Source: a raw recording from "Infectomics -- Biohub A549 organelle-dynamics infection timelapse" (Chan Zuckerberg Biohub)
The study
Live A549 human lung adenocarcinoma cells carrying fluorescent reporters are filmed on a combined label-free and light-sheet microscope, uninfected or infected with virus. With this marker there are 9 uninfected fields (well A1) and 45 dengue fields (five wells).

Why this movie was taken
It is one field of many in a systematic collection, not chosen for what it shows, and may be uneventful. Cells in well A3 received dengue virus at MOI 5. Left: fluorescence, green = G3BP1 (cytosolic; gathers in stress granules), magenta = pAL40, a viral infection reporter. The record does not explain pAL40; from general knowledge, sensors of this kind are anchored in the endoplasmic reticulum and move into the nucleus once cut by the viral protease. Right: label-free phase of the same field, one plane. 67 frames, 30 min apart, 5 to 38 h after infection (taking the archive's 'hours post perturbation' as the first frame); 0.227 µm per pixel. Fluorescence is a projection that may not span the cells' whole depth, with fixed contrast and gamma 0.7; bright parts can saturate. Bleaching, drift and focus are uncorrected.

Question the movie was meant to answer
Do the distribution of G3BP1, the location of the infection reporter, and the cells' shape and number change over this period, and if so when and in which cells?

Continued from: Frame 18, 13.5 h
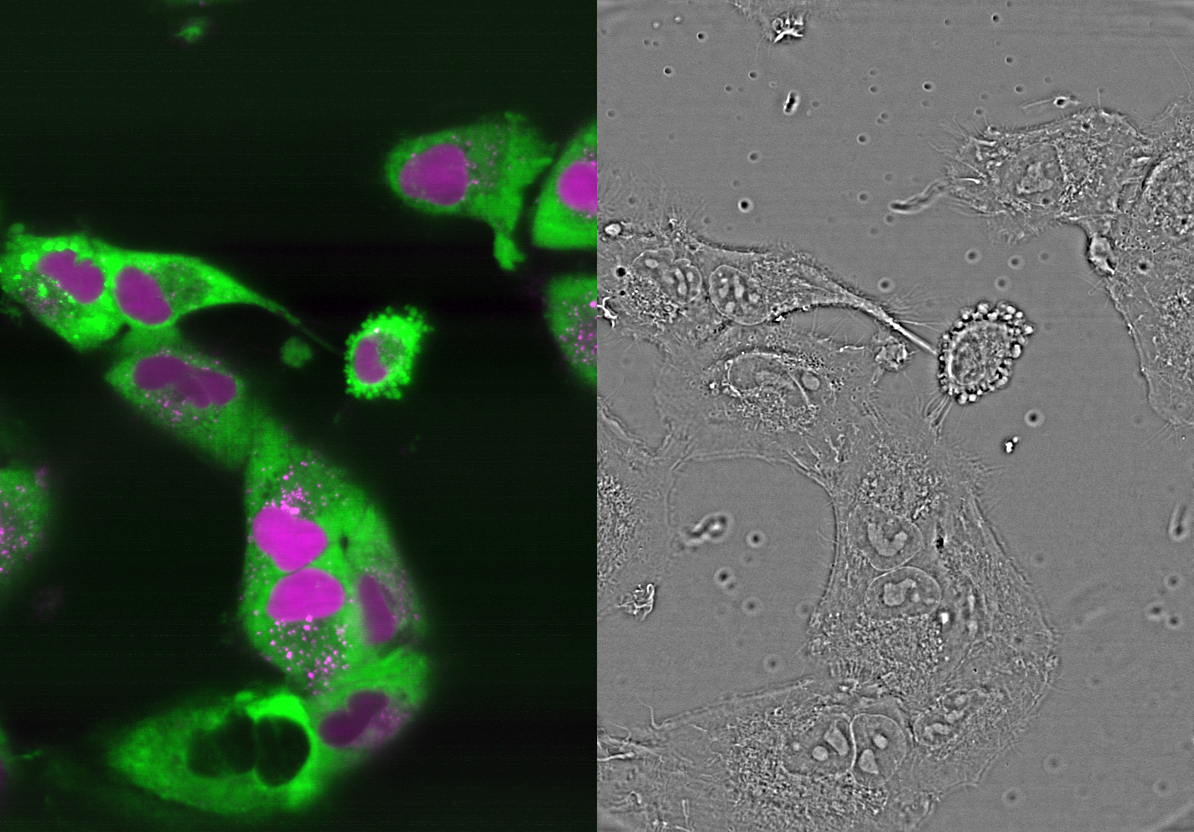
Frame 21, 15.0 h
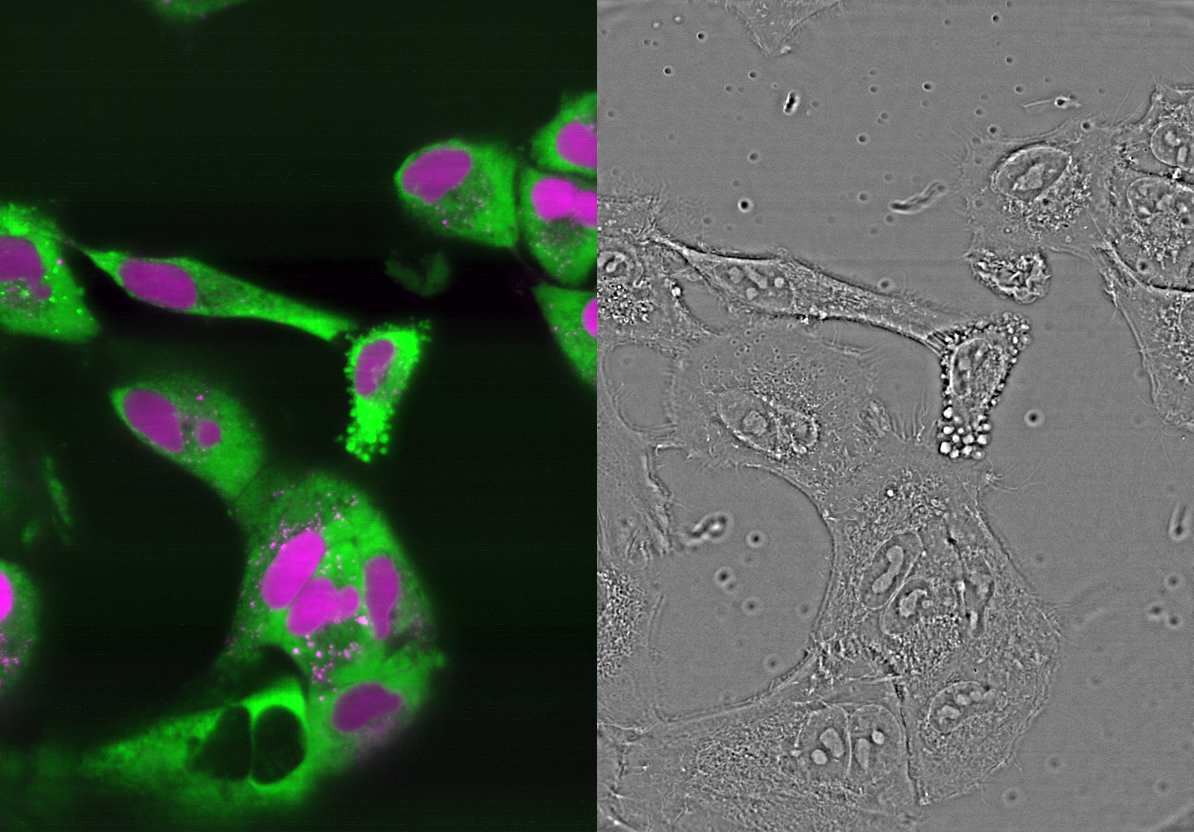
G3BP1 now probably condenses into stress granules in two cells, at different times. The two-lobed daughter keeps compact G3BP1 foci around its nucleus through 14.5 h and shows fewer at 15 h. The second responder forms bright perinuclear foci only at 14 h and has lost nearly all by 14.5 h. Brief, unsynchronised assembly fits transient stalling of translation initiation, perhaps after viral RNA is sensed. In other work dengue-infected hepatoma cells form only a few, sporadically oscillating granules (PMC5225315), but one frame cannot establish oscillation here. The first responder forms no clear foci, so sensor release does not by itself predict granules.

The lower daughters' nuclei gain pAL40, suggesting continuing release; the binucleate-looking cell, having no usable sensor, cannot report. The lobed nucleus resolves into a large and a small body, and the second responder's nucleus also becomes indented; perinuclear membranes may be pressing on both. The blebbing sister elongates and gathers its blebs at one end, so it is recovering adhesion. A cell near the right-hand cluster rounds at 14 h and divides by 14.5 h; its daughters regain bright nuclear pAL40.

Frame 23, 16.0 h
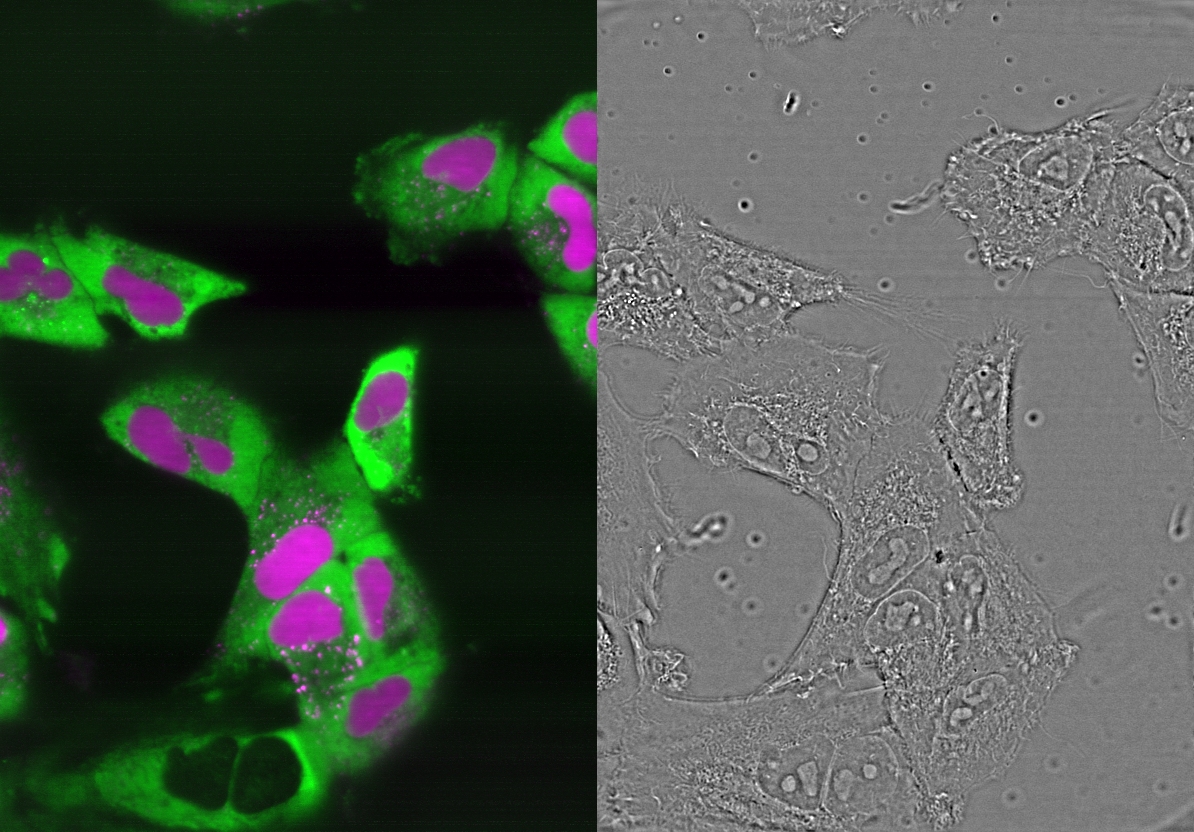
The sisters from the upper division complete their separation and re-establish adhesion. The blebbing sister resorbs most of its blebs by 15.5 h and becomes smooth-edged against the chain by 16 h, so its contraction was reversible rather than death. The elongated sister withdraws the process that reached it, leaving retraction fibres, and broadens against the multilobed daughter.

Small perinuclear G3BP1 foci remain in that multilobed daughter at 16 h, although the brighter ones are gone. This supports stress granules, but at a low level; the other cells, including both strong responders, keep G3BP1 largely dispersed.

Nuclear shape proves plastic. The second responder's indented nucleus rounds up by 16 h, while a right-hand cell's nucleus curves into a kidney shape beside pAL40 puncta, probably under changing cytoskeletal or membrane forces. In the lobed-nucleus cell the smaller body enlarges and a thin pAL40 neck seems to link it to the larger, so this is probably one constricted nucleus. Responders retain nuclear pAL40; the binucleate-looking cell stays negative.

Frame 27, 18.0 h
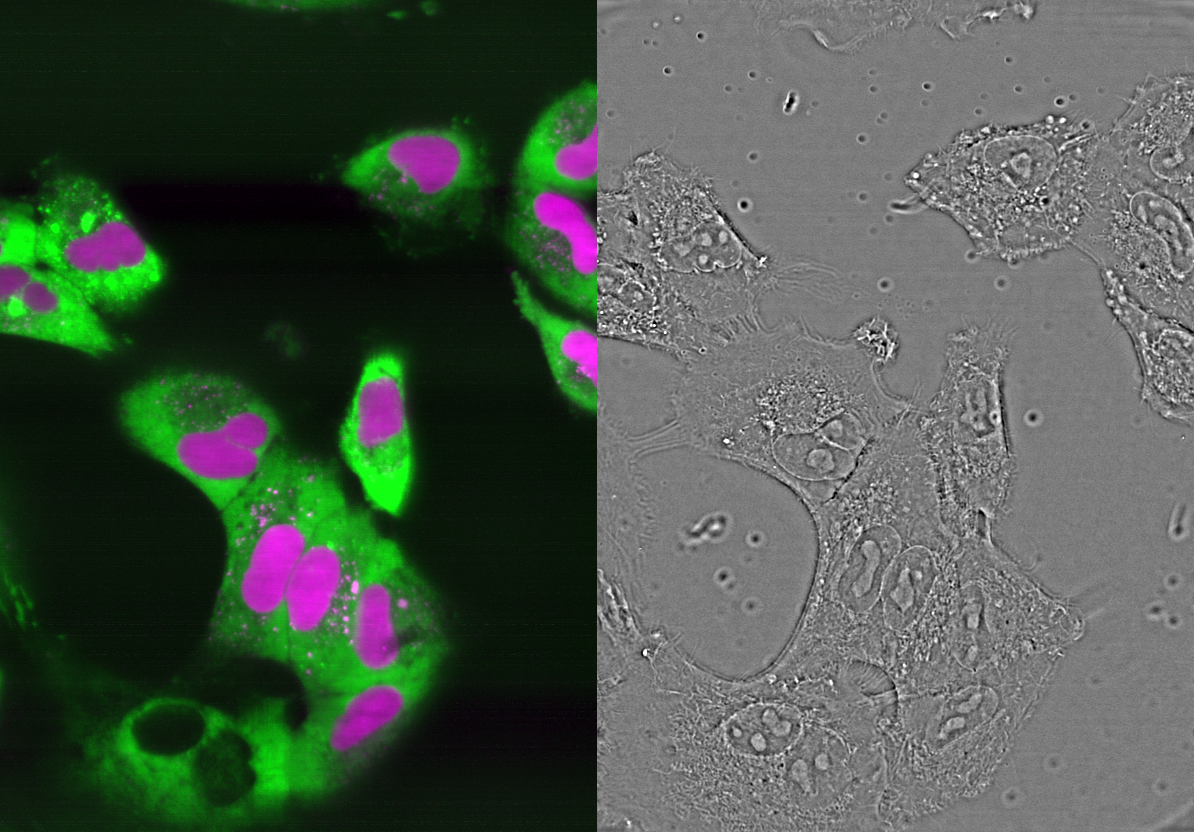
G3BP1 condensation now strengthens and spreads to a neighbouring daughter cell. In the multilobed daughter, small perinuclear foci gather into a coarser cluster by 17 h and remain as a bright compact body through 18 h, so this assembly persists rather than being brief. The elongated daughter touching it, which comes from a different division, keeps smooth G3BP1 until 17.5 h, then shows many large and small foci at 18 h. Stress granules are the best reading, probably reflecting stalled translation initiation, though this cell's edge is blebbing and some larger patches may be membrane protrusions. Both cells have less nuclear pAL40 than the strong responders, which form no comparable foci, so the amount of released sensor does not predict granules.

The binucleate-looking cell contracts around 17 h and respreads by 18 h. A right-hand cell rounds at 17 to 17.5 h with G3BP1 and pAL40 intermixed; a nucleated cell there at 18 h suggests mitosis, but the field edge hides any sister. The lobed nucleus folds into two abutting bodies with a clear boundary, reopening the possibility of two nuclei.

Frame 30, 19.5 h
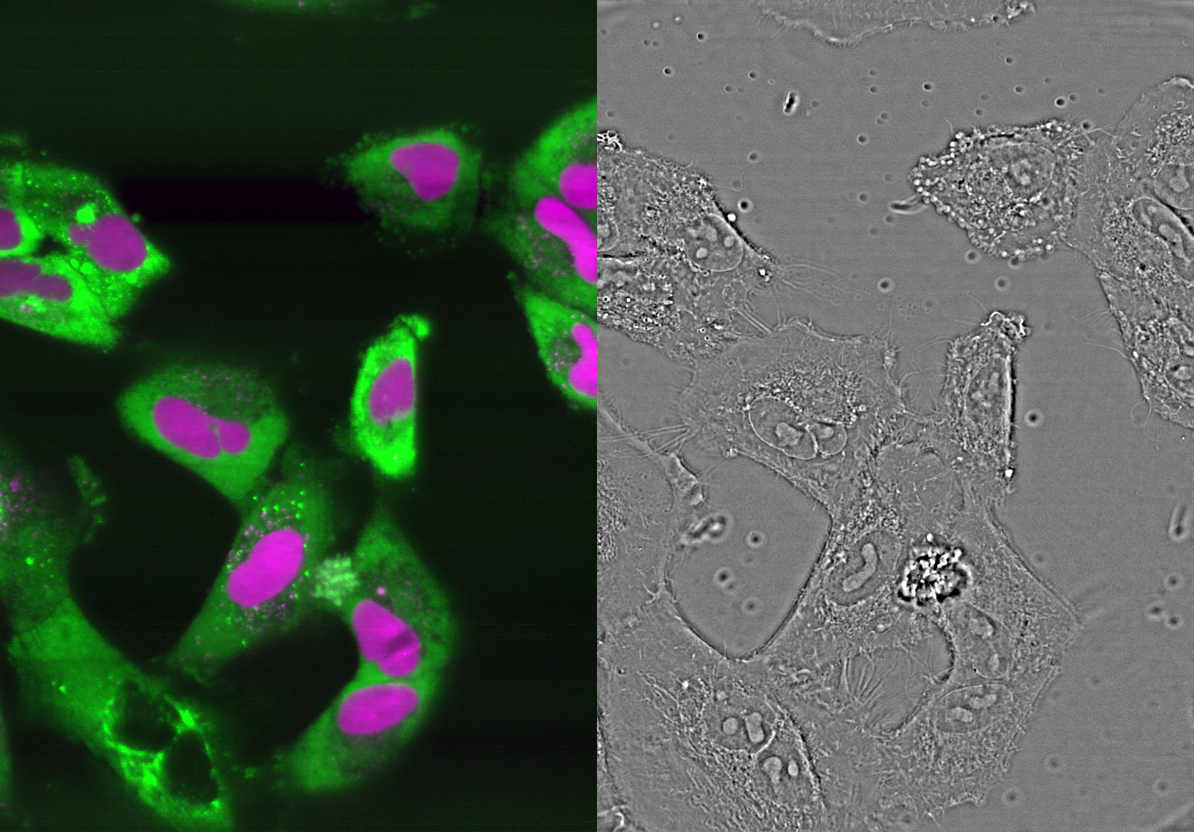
The second of the two strong responders, the one that briefly formed G3BP1 foci at 14 h, dies, probably by apoptosis. It is intact at 18.5 h, but by 19 h it has collapsed into a compact, densely blebbed body without a recognisable nucleus. By 19.5 h this has shrunk further and faded, as expected if contents leak through failing membranes; no daughters re-form, which argues against mitosis. Infection may have driven the death, but high nuclear pAL40 alone cannot prove that.

The surviving first responder forms small, discrete G3BP1 foci beside its nucleus at 19.5 h, having largely lacked them at 19 h. They resemble stress granules, so strong sensor release does not preclude assembly. The binucleate-looking cell changes earlier and more strongly: by 19 h, G3BP1 gathers around both nuclei in foci and coarse, connected patches, which persist at 19.5 h. This cell carries no detectable sensor, in nucleus or cytoplasm, so its dark nuclei say nothing about protease activity and it may well be infected. The network-like patches could also be cytosol squeezed between perinuclear membranes.

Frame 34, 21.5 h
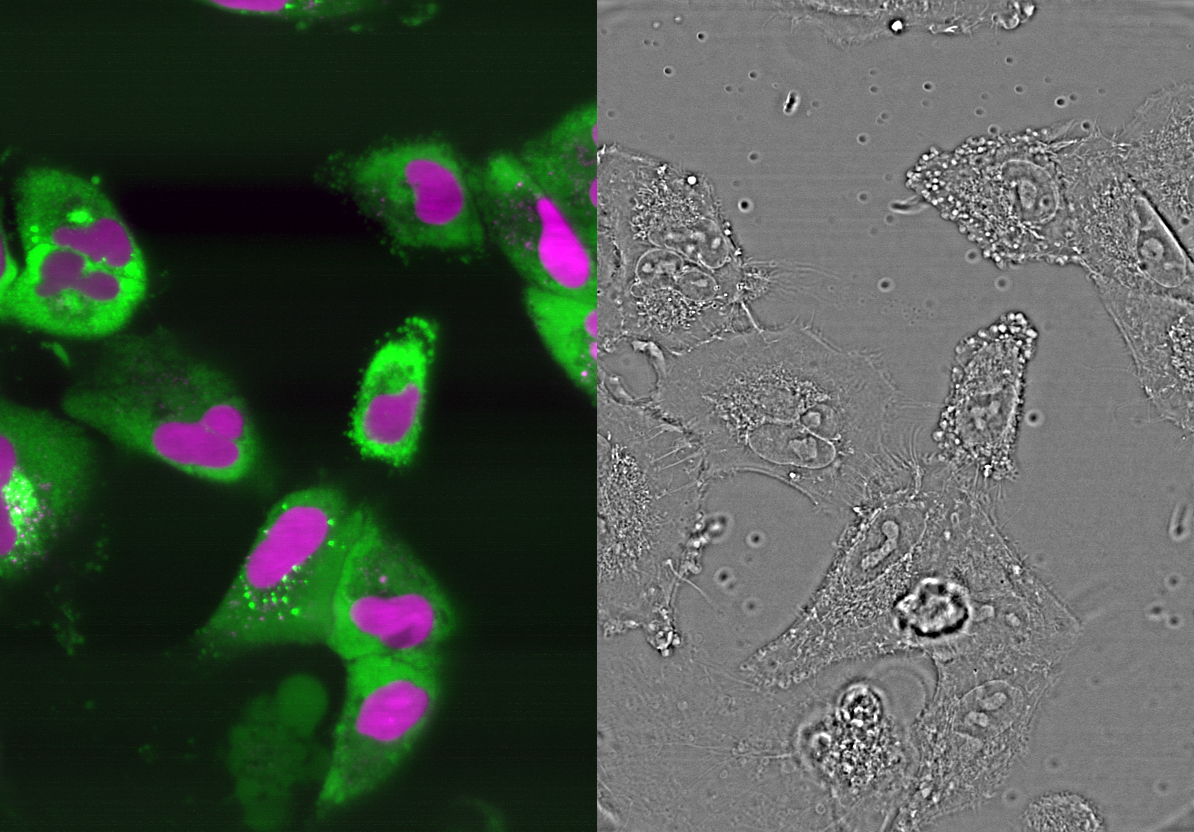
The binucleate-looking cell now dies, abruptly and probably by a lytic route. Its coarse perinuclear G3BP1 patches thin from 20 h, with remnants at 20.5 h, and are gone by 21 h. It is then still spread with nucleoli, but small G3BP1 foci dot its cytoplasm and brighter bodies, probably blebs or fragments, fringe its edge. By 21.5 h a granular remnant beside a pale, swollen bubble is all that remains, and most G3BP1 is gone, as expected when the plasma membrane ruptures. Because this cell carries no detectable sensor, its death cannot be related to protease activity; unreported infection remains possible.

The surviving responder keeps discrete G3BP1 foci throughout, shifting toward one end of its bright nucleus. This two-hour persistence strengthens the stress-granule reading. In the cell at the left edge, a juxtanuclear cluster of G3BP1 grows from 20 h, overlapping pAL40 puncta, so lysosomal or aggregated material is an alternative. The elongated daughter loses most of its scattered foci but retains one compact body beside its nucleus, while in the multilobed daughter below the compact cluster fades to a loose patch. The once-blebbing sister blebs again from 21 h, its nucleus intact.

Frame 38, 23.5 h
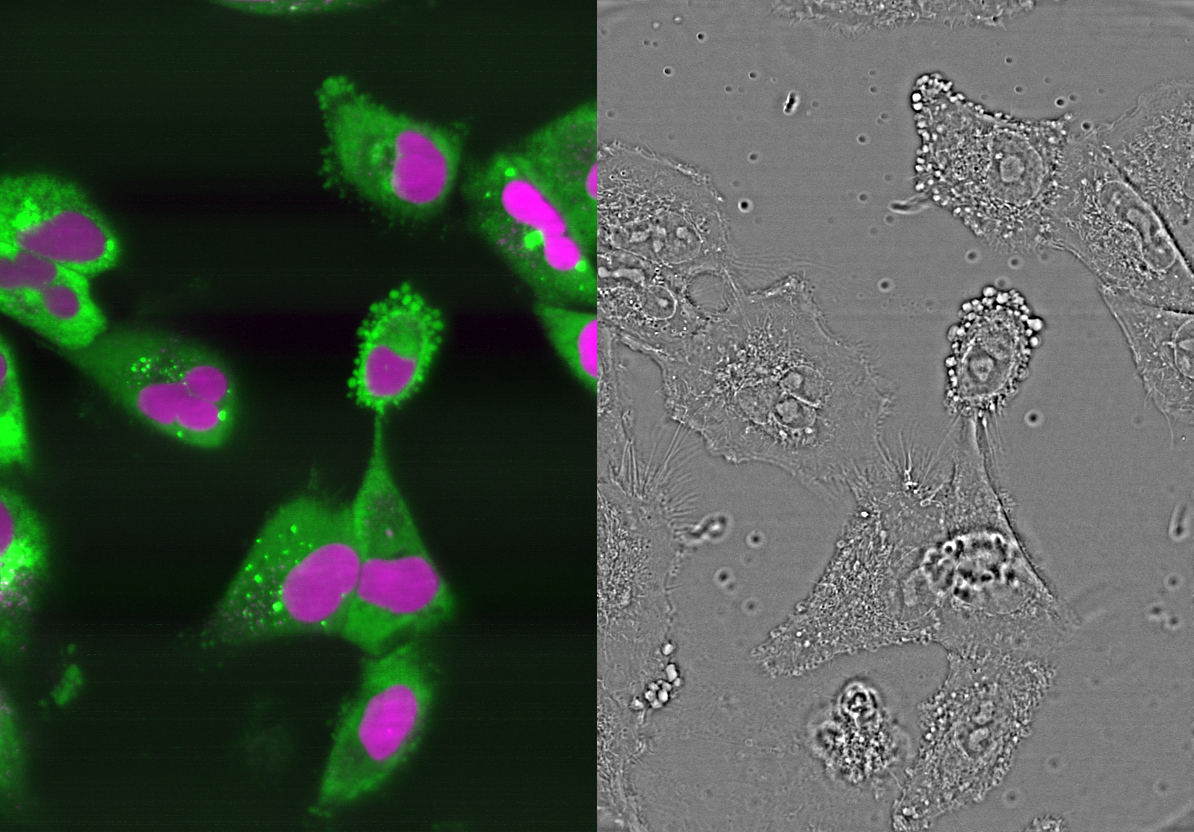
Two more cells now assemble G3BP1 foci, probably stress granules, as translation initiation stalls in each. The lobed-nucleus cell has smooth G3BP1 until 22 h, gains scattered small foci at 22.5 h, and gathers many into a perinuclear cluster by 23.5 h, the usual behaviour of granules that move and coalesce. A right-hand cell with very strong nuclear pAL40 also condenses G3BP1 at 22.5 h; it then keeps large bodies beside its nucleus, which constricts into an hourglass. The lobed nucleus, once low, now also holds clear pAL40, so granules increasingly appear in sensor-releasing cells, yet the two chain cells with similar nuclear signal still lack them. The surviving responder keeps its foci.

The blebbing sister smooths briefly at 22.5 h, then rounds under dense blebs by 23.5 h, its nucleus intact, while a chain cell stretches a thin process toward it, probably along a remaining adhesion. The dead binucleate cell loses its residual G3BP1 by 22 h, supporting lysis.

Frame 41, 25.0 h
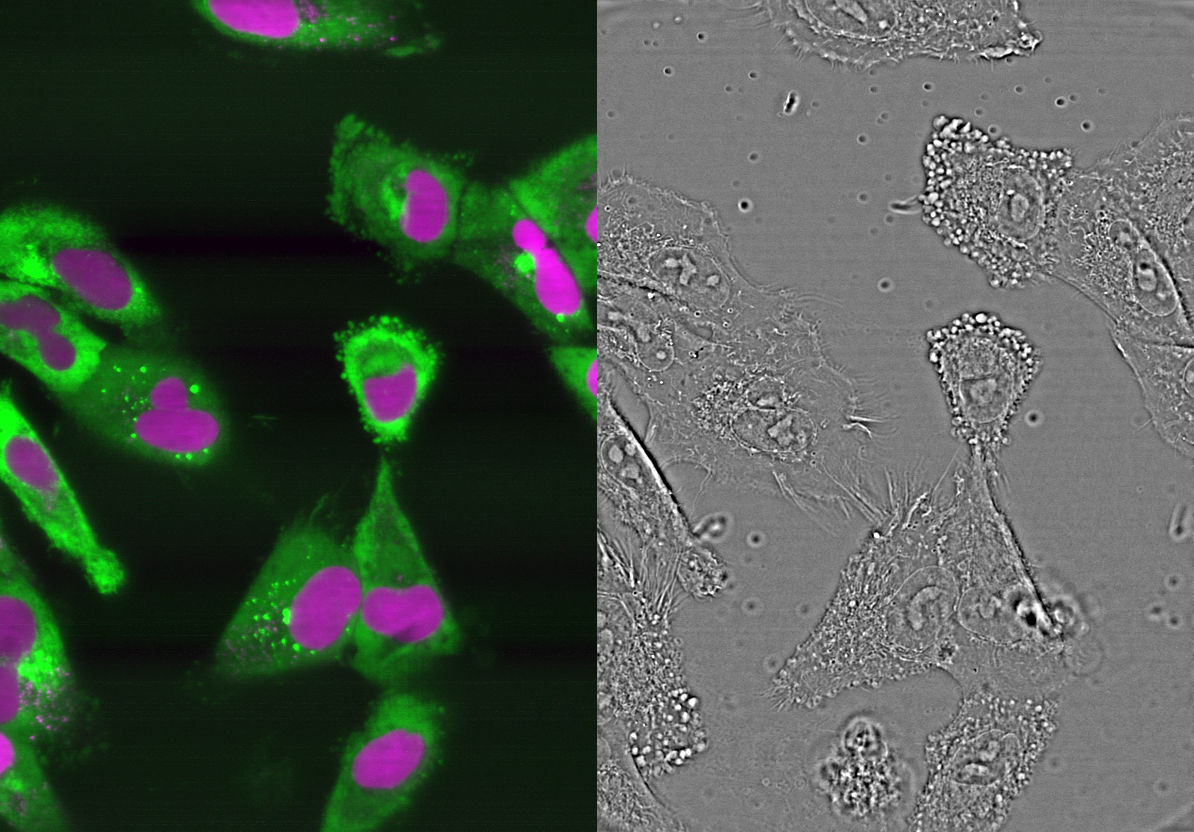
Stress granules now look stable and are coarsening in the responding cells. In the lobed-nucleus cell, the crowded small foci give way to fewer, mostly larger ones spread around the nucleus by 25 h, as expected if granules fuse or some dissolve. The surviving responder keeps its foci, the largest against its nucleus. The right-hand cell goes from two main G3BP1 bodies to one lodged in its nuclear waist. Persistence for hours suggests sustained translational stress rather than brief cycling, although the chain cells still lack foci despite strong nuclear pAL40.

The blebbing sister broadens again under finer blebs, nucleus intact, so it is not dying yet. A rounded G3BP1-poor zone flattens its nucleus, and a similar zone sits in the upper blebbing cell, whose nucleus curves around it by 25 h; packed membranes, perhaps virus-remodelled ER, could exclude cytosol there. No cell visibly divides or dies. A top-edge cell with bright nuclear pAL40 appears mainly because the field shifts.

